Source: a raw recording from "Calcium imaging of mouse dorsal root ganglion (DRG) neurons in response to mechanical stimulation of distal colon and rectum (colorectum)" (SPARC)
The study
The authors remove the colorectum with its spinal nerves and DRGs (T12 to S1), keep them alive at 32–34 °C, and record ganglion activity while stimulating the colorectum mechanically (distension, mucosal shear) and then chemically, to characterize the chemosensitivity of its afferents and map them across ganglia.

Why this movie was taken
It is one of many recordings, each of one ganglion under one stimulus. Here it is the L2 ganglion of a male mouse, 20.8 weeks, zymosan group. The file name suggests graded distension (15 to 60 mmHg); onset times are not recorded. VGLUT2 sensory neurons express GCaMP6f, brighter when calcium rises; only a small share of a ganglion's neurons serve the colon. Widefield. Top: fluorescence, reduced in size. Bottom: same field, aligned, each spot's rise over its baseline relative to its surroundings (black none, white 4%), lightly smoothed; whole-field changes are hidden, and movement, focus shifts or debris can light it up. 175 frames, 0 to 34.8 s, one in 12 kept, so brief events can be missed. The record's frame rate and pixel size don't fit this file; scale unknown.

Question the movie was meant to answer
Do any neurons in this ganglion change their calcium signal during the recording, and if so, where and when?

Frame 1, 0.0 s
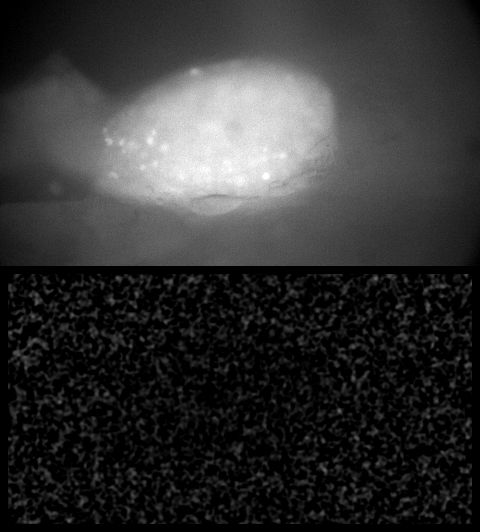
The L2 dorsal root ganglion fills the middle of the field as an oval packed with sensory cell bodies, with a nerve or root probably joining at its tapered end. Each neuron has one axon that splits, sending one branch to the periphery and one to the spinal cord. When the colorectal wall stretches, mechanically gated channels in afferent endings depolarise them. Spikes travel inward and can invade the soma, opening voltage-gated calcium channels. GCaMP6f binds that calcium and brightens within a fraction of a second, then fades more slowly, so a distension-sensitive neuron should appear as a soma-sized spot that rises and decays. Few L2 neurons serve the colon, so sparse responders are expected; zymosan, used elsewhere to sensitise colonic afferents, might lower their thresholds.

At present the ganglion looks quiet. A cluster of somata near the tapered end and several along one long edge already stand out, but this is resting brightness: strong GCaMP expression, raised resting calcium or a position near focus could each explain it. The change map holds only fine noise over the ganglion, with no soma above its baseline. The slightly stronger patch lies over tissue beside the ganglion and is more likely slight movement than neuronal firing.

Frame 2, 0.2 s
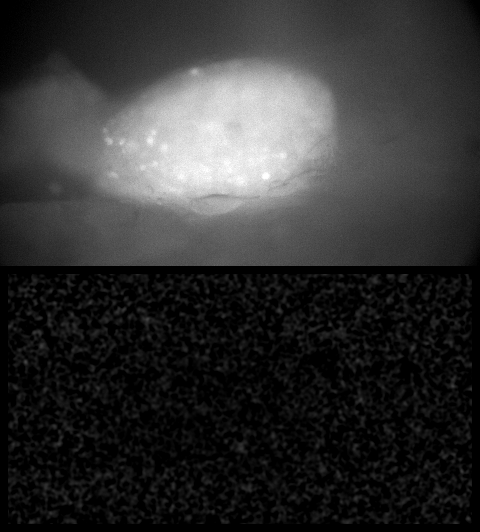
The ganglion's neurons stay at rest over this fifth of a second: no soma rises above its baseline, and the bright cell bodies near the tapered end and along the long edge keep the same brightness. GCaMP6f brightens quickly enough that a strong burst of spikes begun just after the first frame could already be showing, so none of the visible neurons has probably fired hard in this interval. Single spikes, or cells deep in the ganglion whose light is scattered, could still go undetected.

The faint patch in the tissue beside the ganglion has largely faded while the somata stayed unchanged, which fits slight movement or noise there better than neuronal calcium. Because the stimulus onset is unknown, this silence may simply precede distension, and does not show that these neurons are insensitive to stretch.

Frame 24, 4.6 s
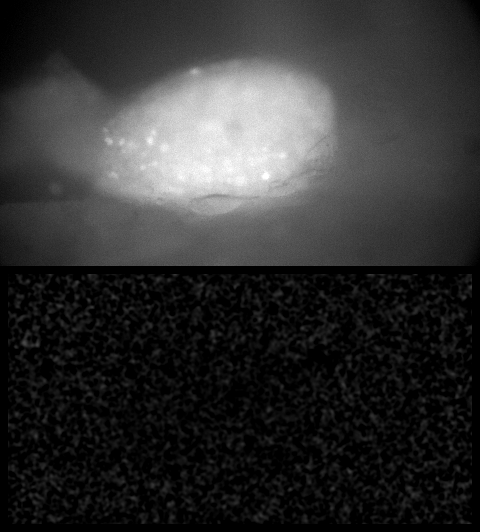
Most of the ganglion's neurons remain at rest through these 4.4 seconds, with one weak exception. A diffuse, roughly soma-sized patch on the ganglion's shoulder, toward the tapered end, rises from about 0.6 s, reaches roughly 1% above baseline at 0.8 to 1.0 s, and is gone by 1.8 s. A transient of about a second would fit a few spikes in a deep soma, since GCaMP6f in DRG somata is reported to return to baseline within 1 to 2 s (PMC6513768). It is small and broad, however, so passing out-of-focus debris is also possible.

The bright somata near the tapered end and along the long edge hold their brightness, and no cell keeps a raised signal. A slowly adapting stretch afferent under steady distension would keep firing and load its soma lastingly, so none of the visible neurons is probably doing that yet.

A faint ring now appears in tissue beyond the tapered end, outside the packed somata, so it more likely reflects movement or debris than a neuron's calcium. The colon may not yet be distended, or the pressure may be below threshold for its L2 afferents.

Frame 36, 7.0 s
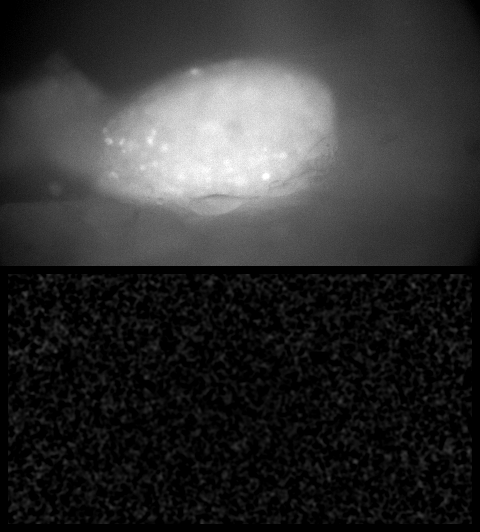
One neuron just inside the margin of the ganglion's blunt end, opposite the tapered end, makes a first small calcium rise. Its fluorescence sits at rest until 5.8 s, jumps to about 2.5 to 3% above that level by 6.0 to 6.2 s, and eases to roughly 2% by 7.0 s. The change map misses it because the map's zero lies above this cell's own resting level. A step within 0.2 s followed by a slower fall is what one or a few spikes would produce as calcium enters through voltage-gated channels and is then pumped out; in other DRG somata a single spike usually adds more than 3% (PMC6513768). No comparable spot elsewhere in the ganglion changes by more than about 0.6%, so shared movement or a focus shift is unlikely.

The bright cells near the tapered end and along the long edge keep their resting brightness. The tissue beyond the tapered end gives a weak patch at 6.6 s, near the earlier ring, gone by 7.0 s; its changing shape outside the packed somata fits debris or slight movement. The colonic pressure at this point is unknown.

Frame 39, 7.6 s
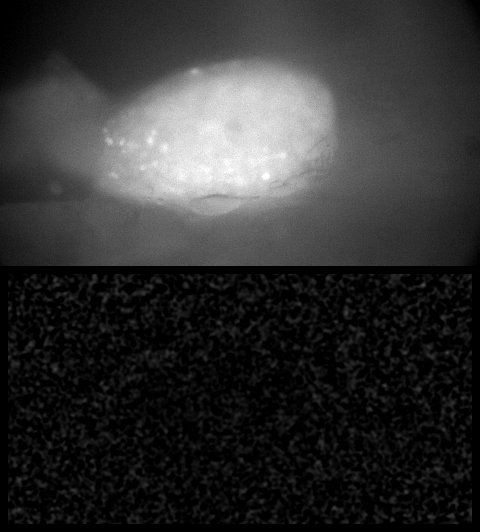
The neuron at the blunt end's margin is still clearing calcium from its first small rise: its fluorescence falls from about 2% above rest at 7.0 s to about 1.2% at 7.6 s, with no new step. A smooth fall over a second or more fits pumps and buffers removing calcium after a few spikes, and it argues against steady firing in this cell so far. The bright cells near the tapered end and along the long edge keep their resting brightness, and there is no sign of a strong burst in any other visible afferent. At 7.6 s a faint, diffuse texture lies along the ganglion's shoulder near the tapered end, but it is no stronger than the noise elsewhere and has no soma shape.

The tissue beyond the tapered end gives a thin streak at 7.2 s that weakens and is almost gone by 7.6 s. It runs along the sloping border of that tissue, probably nerve or root, as expected if the border shifts slightly against its darker surroundings. This favours small tissue movement there over calcium in a neuron, although drifting debris remains possible.

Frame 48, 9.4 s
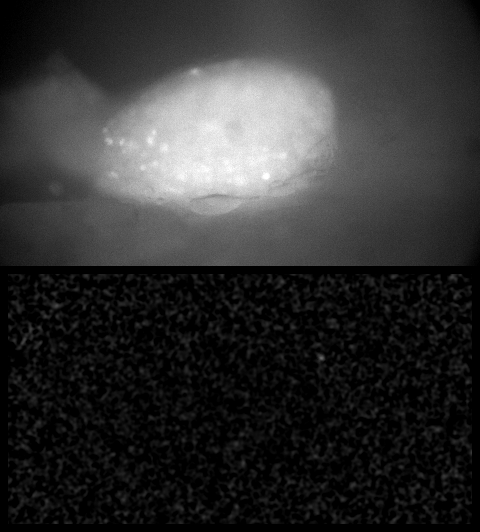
The neuron just inside the blunt end's margin raises its calcium a second time, and more strongly. Its fluorescence starts to climb at about 8.0 s, from roughly 1 to 2% above rest, passes 3.6% at 8.6 s and reaches about 5.6% by 9.2 to 9.4 s. The change map, whose zero lies above this cell's rest, shows only the top of this as a faint spot from about 8.6 s that grows in place to 1.6%. A climb spread over more than a second is slower than GCaMP6f needs to report one spike, so a short train probably invaded the soma, each spike adding calcium before the last was cleared.

The spot keeps its place and soma-like size as it grows, and nearby stretches of the margin stay within about 0.4% of rest, so movement or drifting debris is unlikely. All other visible somata, including the bright resting ones, stay at baseline. A colonic afferent nearing its threshold would behave this way, as would spontaneous firing; without a pressure record the cause remains unknown.

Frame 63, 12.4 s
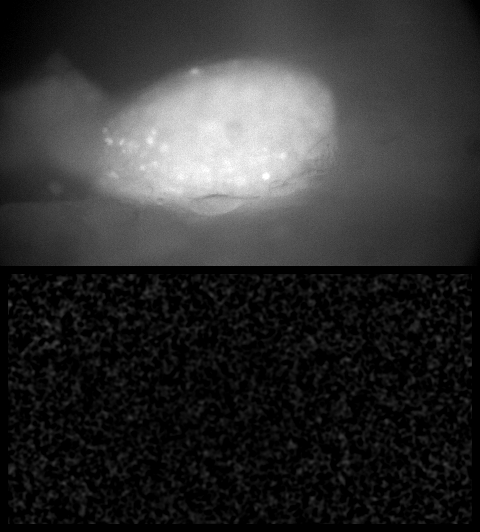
The neuron at the blunt end's margin clears the calcium of its second rise and returns to rest. Its fluorescence falls smoothly from about 5.6% above rest at 9.4 s to 3.7% at 10.0 s and roughly 3% at 11.0 s, and is within about 0.5% of rest at 12.0 to 12.4 s. The change map loses it earlier, by about 10.6 s, because its zero lies above this cell's resting level. A fast rise followed by a fall with a time constant of roughly 1.7 s is the shape expected of GCaMP6f after a short run of spikes, as pumps and buffers outpace calcium entry; recovery within 1 to 2 s is usual in DRG somata (PMC6513768). The slight shoulder near 10 to 11 s could mean a few late spikes.

The slow decay in place makes passing debris or margin movement an unlikely source. It also shows how quickly this soma empties once its firing stops: nearly complete within about 2.5 s. No other visible soma rises above baseline during these 3 seconds, so there is no recruited response yet, and the colonic pressure remains unknown.

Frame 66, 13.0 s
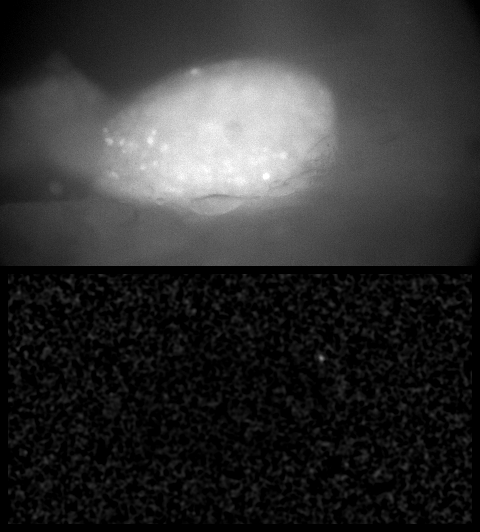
The neuron just inside the margin of the blunt end starts a third and steeper calcium rise. Its fluorescence is within 0.5% of rest at 12.4 s, at about 2.5% above rest at 12.6 s, 3.3% at 12.8 s and 6.4% at 13.0 s; on the change map the compact spot stands out from 12.8 s and reaches about 2% by 13.0 s. A climb this fast fits GCaMP6f binding calcium that enters through voltage-gated channels as spikes invade the soma, and within 0.6 s it already exceeds the peak of the rise at 9.4 s.

The spot lies in the same place as that rise, to within a small fraction of a soma, so it is almost certainly the same cell firing again. Movement should also brighten the adjoining edge, which stays at noise level, and debris would be unlikely to return to one soma repeatedly.

All other visible somata stay at baseline, so the response is confined to one cell. It could be a stretch-sensitive colonic afferent or a spontaneously active neuron.

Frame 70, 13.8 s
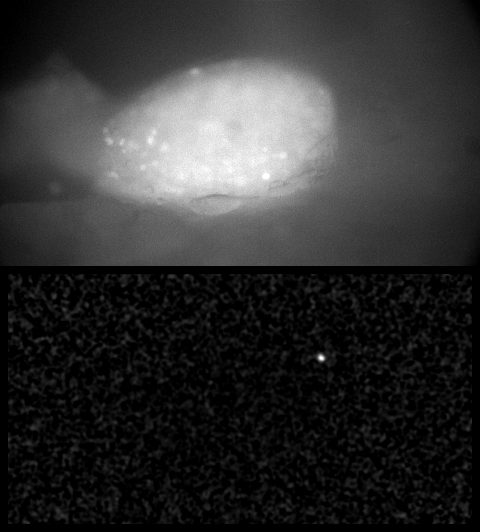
One neuron just inside the margin of the blunt end is now clearly loading with calcium. Its soma-sized spot climbs step by step in the same place, from about 2% at 13.0 s to the 4% ceiling of the map by 13.8 s. Measured against its own resting level and without that ceiling, its fluorescence reaches about 9%, three times its first step at 6 s. A single spike should bring GCaMP6f to its peak well within this time. A climb lasting about 1.2 s from 12.6 s therefore suggests a train of spikes, each letting in calcium through voltage-gated channels faster than pumps and buffers clear it.

This growth, with the position fixed and the adjoining margin still at noise level, makes drifting debris or tissue movement very unlikely. All other visible somata stay at baseline, including the bright resting ones, so the activity belongs to one cell rather than the whole ganglion. A colonic stretch afferent reaching threshold would fit, as would spontaneous firing; without the pressure trace they cannot be separated.

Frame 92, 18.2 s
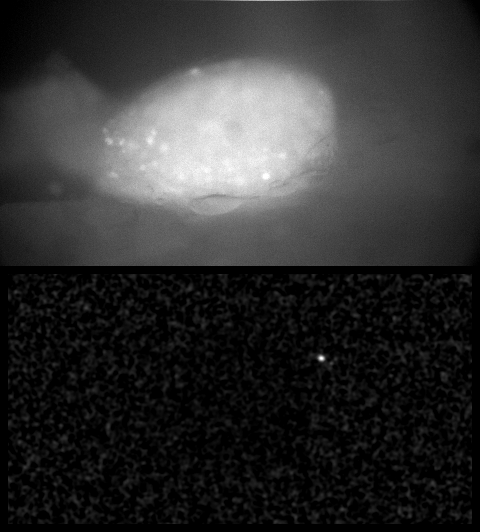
The responding neuron just inside the blunt end's margin keeps its calcium high for another 4.4 seconds. Its compact spot stays in place, close to the map's 4% ceiling at every sampled moment from 13.8 to 18.2 s, and its unclipped fluorescence holds at about 8.5 to 9% above rest. The same cell emptied almost completely within about 2.5 s after its rise at 9.4 s, so a brief burst would have faded by now. The soma is most likely still being invaded by spikes, with calcium entry roughly balancing pumping and buffering.

A stretch afferent under maintained or rising distension could do this. L2 afferents, however, reach the colon through the splanchnic pathway, where muscular afferents are a minority and adapt faster to maintained distension than pelvic ones (PMC6288476), so ongoing spontaneous firing is a serious alternative. The bright resting cells stay at baseline. A weak, diffuse patch on the shoulder toward the tapered end returns at 16.0 to 16.6 s where one appeared near 1 s, at under 1%; a deep soma firing a few spikes is possible, but no second cell is sustained.

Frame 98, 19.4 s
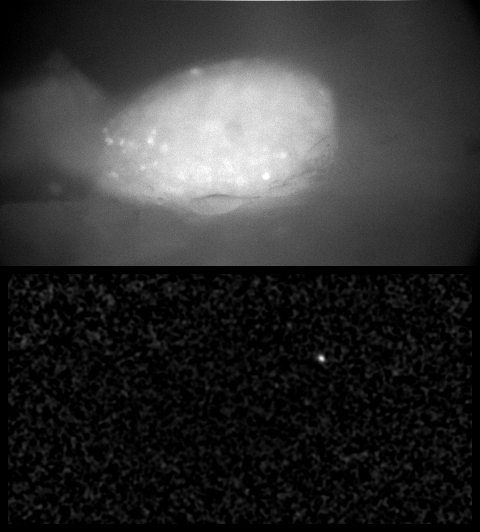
The responding neuron just inside the blunt end's margin still holds its calcium high, almost seven seconds after its rise began at about 12.6 s. Its spot is present in the same place at every sampled moment from 18.2 to 19.4 s. Its unclipped fluorescence stands at about 8.2 to 8.4% above rest, perhaps slightly under the 9% of 14 s; the difference is close to frame-to-frame noise and does not yet establish a decay.

Calcium left over from one short burst should have gone by now, because this soma cleared most of its 9.4 s rise within about 2.5 s. Continued spiking that replaces the calcium as it is pumped out therefore remains the likelier explanation, whether driven by colonic stretch or spontaneous. No other visible soma is recruited. If distension is the cause, either the pressure has not reached the thresholds of further L2 afferents, or this is the only visible cell that responds to it.

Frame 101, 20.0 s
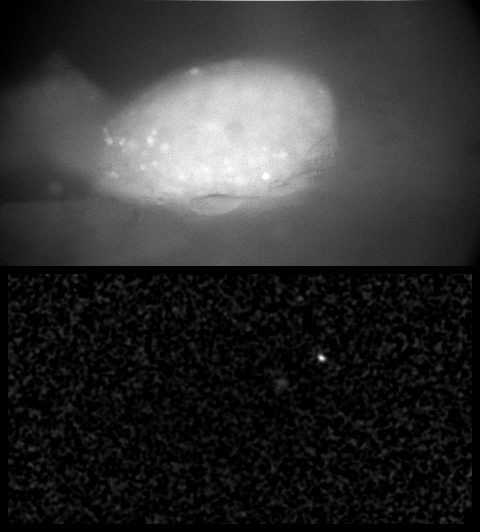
A second neuron may be starting to respond, deeper inside the ganglion between its centre and the blunt end. A faint, diffuse patch, at noise level at 19.4 s and barely present at 19.6 s, appears at 19.8 s and is still in the same place at 20.0 s, at roughly 1% on the smoothed map. In the fluorescence itself it is sharper in time: nearly 2% at 19.8 s and half that at 20.0 s. It is broader and dimmer than the first responder's spot, as expected if calcium rises in a soma below the focal plane, its light blurred by the tissue above. One or two spikes there would fit such a quick rise and fall; out-of-focus debris drifting over the ganglion could look similar. Growth or repeats in place would favour a neuron.

The first responder, just inside the blunt end's margin, stays near the map's 4% ceiling, at a little over 8% above rest unclipped. Its spiking probably continues. The bright resting somata stay at baseline.

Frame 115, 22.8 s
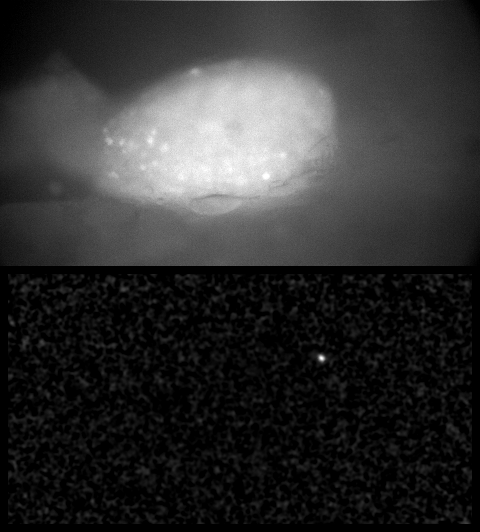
The responding neuron just inside the blunt end's margin still holds its calcium high, about ten seconds after its rise began. Its spot stays in place near the map's 4% ceiling from 20.0 to 22.8 s, and a slightly weaker moment at 21.8 s recovers by 22.6 s. Its unclipped fluorescence is about 8.1 to 8.4% above rest, against 9% at 14 s, so a slow sag may be under way beneath these dips. Repeated spikes are probably still replacing most of the calcium that pumps remove. A stretch afferent adapting gradually under maintained distension would behave this way, but so would a tonically, spontaneously active neuron.

The possible second responder deeper in the ganglion did not build up: its diffuse patch is gone by 20.4 s and does not return, so a sustained recruitment is not supported. A few spikes in a deep soma could fade this quickly. Similarly weak, brief patches appear at the same place in other recordings of this ganglion, which makes randomly drifting debris less likely than such a soma or a fixed optical feature. Sustained activity remains confined to one cell.

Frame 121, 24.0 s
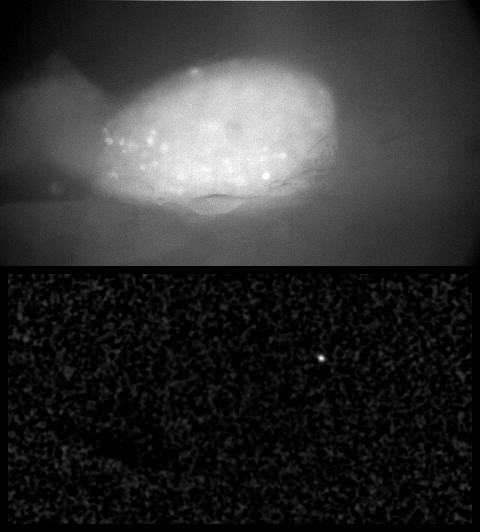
The responding neuron just inside the blunt end's margin keeps its calcium high, more than eleven seconds after its rise began. Its spot stays in place near the map's 4% ceiling through 24.0 s, and its unclipped fluorescence is about 8% above rest, down from 9% at 14 s. So gradual a fall fits spikes that still replace most of the calcium pumped out, perhaps at a slowly declining rate. No other visible soma joins it.

At 24.0 s the change map darkens along the ganglion's lower border near the tapered end, over a band many somata long. The fluorescence there is unchanged at this moment, and the bright somata and the border hold their positions, so neither falling calcium nor a tissue shift is seen; because the map is smoothed in time, it may be spreading a very brief disturbance from a neighbouring moment. Calcium falling in many neurons at once would not be expected to follow the border in any case. The responder lies at the opposite end and does not change. New signals near the tapered end now need more caution.

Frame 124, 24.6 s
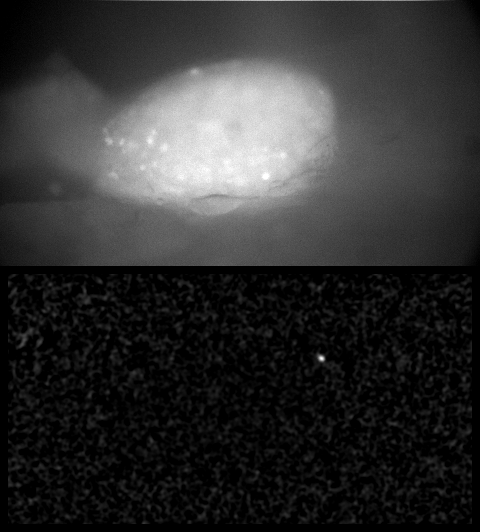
The disturbance near the tapered end proves to be a passing shadow, while the responding neuron at the blunt end keeps its calcium high. At 24.2 s, for one sampled moment, the tapered end dims by about 5% in a large patch that runs across the ganglion's border into the tissue below it, which dims by about 3%; by 24.4 s both are fully back. Neurons could not lose and regain calcium together this fast, nor would tissue without packed somata dim with them. The bright somata beneath stay in place, so the tissue has not visibly shifted. An out-of-focus object crossing the light path fits best. The apparent rise just outside the ganglion arises because the map compares each spot with its dimmed surroundings.

The responder's spot stays compact throughout, at about 8% above rest some twelve seconds after onset, so its spiking probably continues. Weak streaks at 24.6 s lie in the tissue beyond the tapered end, outside the packed somata, and no second neuron is recruited.

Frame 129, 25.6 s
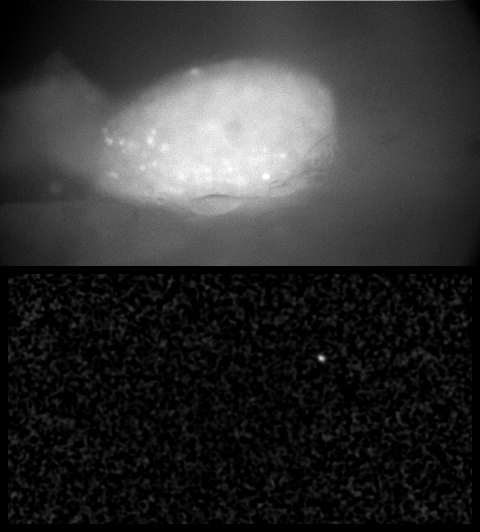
The responding neuron just inside the blunt end's margin still holds high calcium, about thirteen seconds after its rise began, so spikes are probably still entering its soma. At 25.6 s its compact spot is slightly weaker on the map, about 3.3%, as it was briefly near 23.5 s before recovering, and a dip of this size is within the scatter. Beneath these dips, however, its unclipped fluorescence has drifted down from about 9% above rest at 14 s to about 8.1%. Slowing spikes, for example as a stretch afferent adapts, would let pumps gain on calcium entry and produce such a gentle sag; silence would have emptied the soma within a few seconds.

The weak streaks in the tissue beyond the tapered end form a ring-like pattern by 24.8 to 25.0 s, weaken at 25.2 s and are almost gone by 25.6 s. Their hollow shape, changing form and position outside the packed somata, close to the ring seen at 4.6 s, fit dust, debris or slight tissue movement better than neuronal calcium. No second neuron is recruited.

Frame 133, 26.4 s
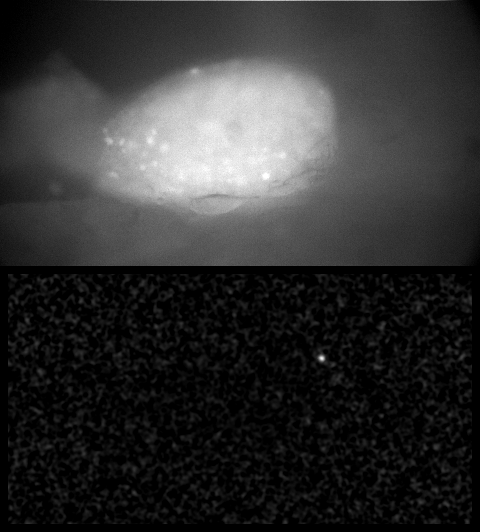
The responding neuron just inside the blunt end's margin keeps its calcium high, now almost fourteen seconds after its rise began. The sharper weakening at 25.6 s did not continue: its compact spot holds through 25.8 and 26.0 s and is a little stronger by 26.4 s. That dip was therefore probably noise, riding on a much slower sag that leaves the unclipped fluorescence at about 8% above rest, against 9% at 14 s. Spikes most likely still replace most of the calcium being pumped out.

A very faint, diffuse patch appears a few soma-widths from the responder, toward the lower margin, at 26.2 and 26.4 s. It is barely above the noise, so it does not yet count as a second neuron. A deep soma starting to load with calcium would grow in place; passing out-of-focus debris would move or vanish. The other visible somata, including the bright resting ones, remain at baseline.

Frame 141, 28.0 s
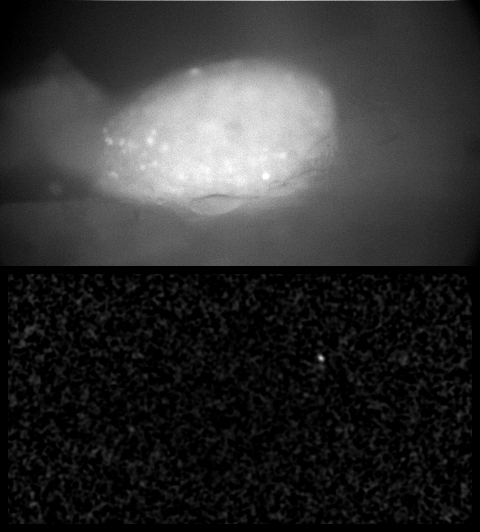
The responding neuron just inside the blunt end's margin still holds raised calcium, about fifteen seconds after its rise began, so spikes probably continue to invade its soma. Its compact spot stays in place throughout, but is somewhat smaller and dimmer by 28.0 s, at roughly 3% on the map. Part of this is scatter, but its unclipped fluorescence has declined from about 9% above rest at 14 s to about 7.5%. So slow a decline means that pumping only slightly outpaces calcium entry, as when a stretch afferent adapts or colonic pressure eases; sudden silence would have emptied this soma within a few seconds, as after its 9.4 s rise.

A weak, compact spot appears among the resting-bright somata near the tapered end at 27.6 s and stands at about 1% by 27.8 to 28.0 s. It may be a second neuron beginning to load, but it is small and needs to grow or hold in place. The faint patch toward the lower margin did not grow and is lost in the noise by 28.0 s. The other visible somata remain at baseline.

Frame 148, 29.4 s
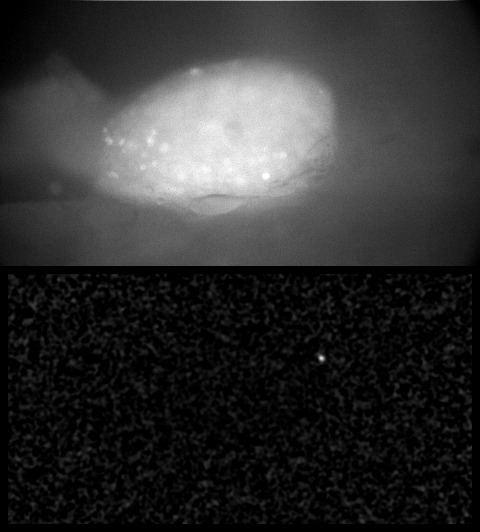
The responding neuron just inside the blunt end's margin keeps its calcium high, almost seventeen seconds after onset. The extra dimming at 28.0 s partly recovers and its unclipped fluorescence is near 7.9% above rest, still below the 9% of 14 s, so spikes probably still replace most of the calcium pumped out.

Two weaker sites also light up. The compact spot among the resting-bright somata near the tapered end strengthens in place to about 1.4% at 28.4 s, fades from 28.6 s and is in the noise by 29.2 s, a rise and fall of about 1.5 s in all. A few spikes in one soma would do this. A streak appears in the tissue beyond the tapered end at 28.2 s, but no shift of the ganglion is detectable and neighbouring bright somata hold their level; in another recording of this ganglion the same place brightens for several seconds, so a neuron is the better reading, though not certain. The diffuse patch deeper in the ganglion, between its centre and the blunt end, returns at 28.4 to 28.6 s, where it appeared at 19.8 s. This repeat favours a deep soma firing sparsely over drifting debris, but a fixed optical feature is not excluded.

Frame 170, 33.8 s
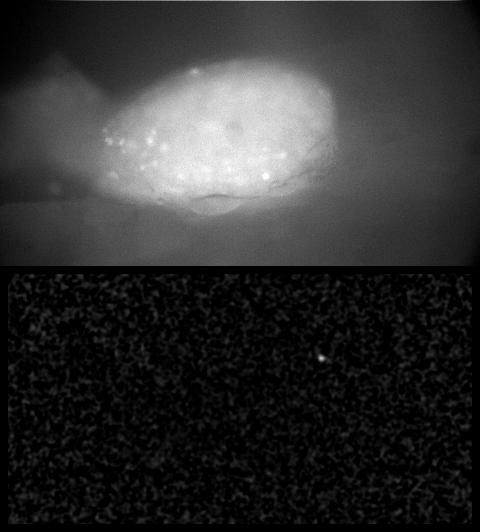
The responding neuron just inside the blunt end's margin still holds raised calcium, more than twenty-one seconds after its rise began at about 12.6 s. Its compact spot stays in place throughout, at roughly 3% on the map at 33.8 s. Single dips recover, but the underlying trend is now clear: its unclipped fluorescence has sagged steadily from about 9% above rest at 14 s to about 7.2%, a loss of about a fifth, while control spots in the ganglion stay flat. This fits entry that falls slowly behind clearance, as in an adapting stretch afferent or a tonic discharge that is slowing. Leftover calcium from a single early burst is ruled out in practice, because the same soma emptied within about 2.5 s after its 9.4 s rise; spikes probably still invade it.

The weak spot among the resting-bright somata near the tapered end does not reappear convincingly, with at most a trace near 30 s, and the deep patch does not return. Sustained activity remains confined to one cell, and without a pressure trace its cause stays open.

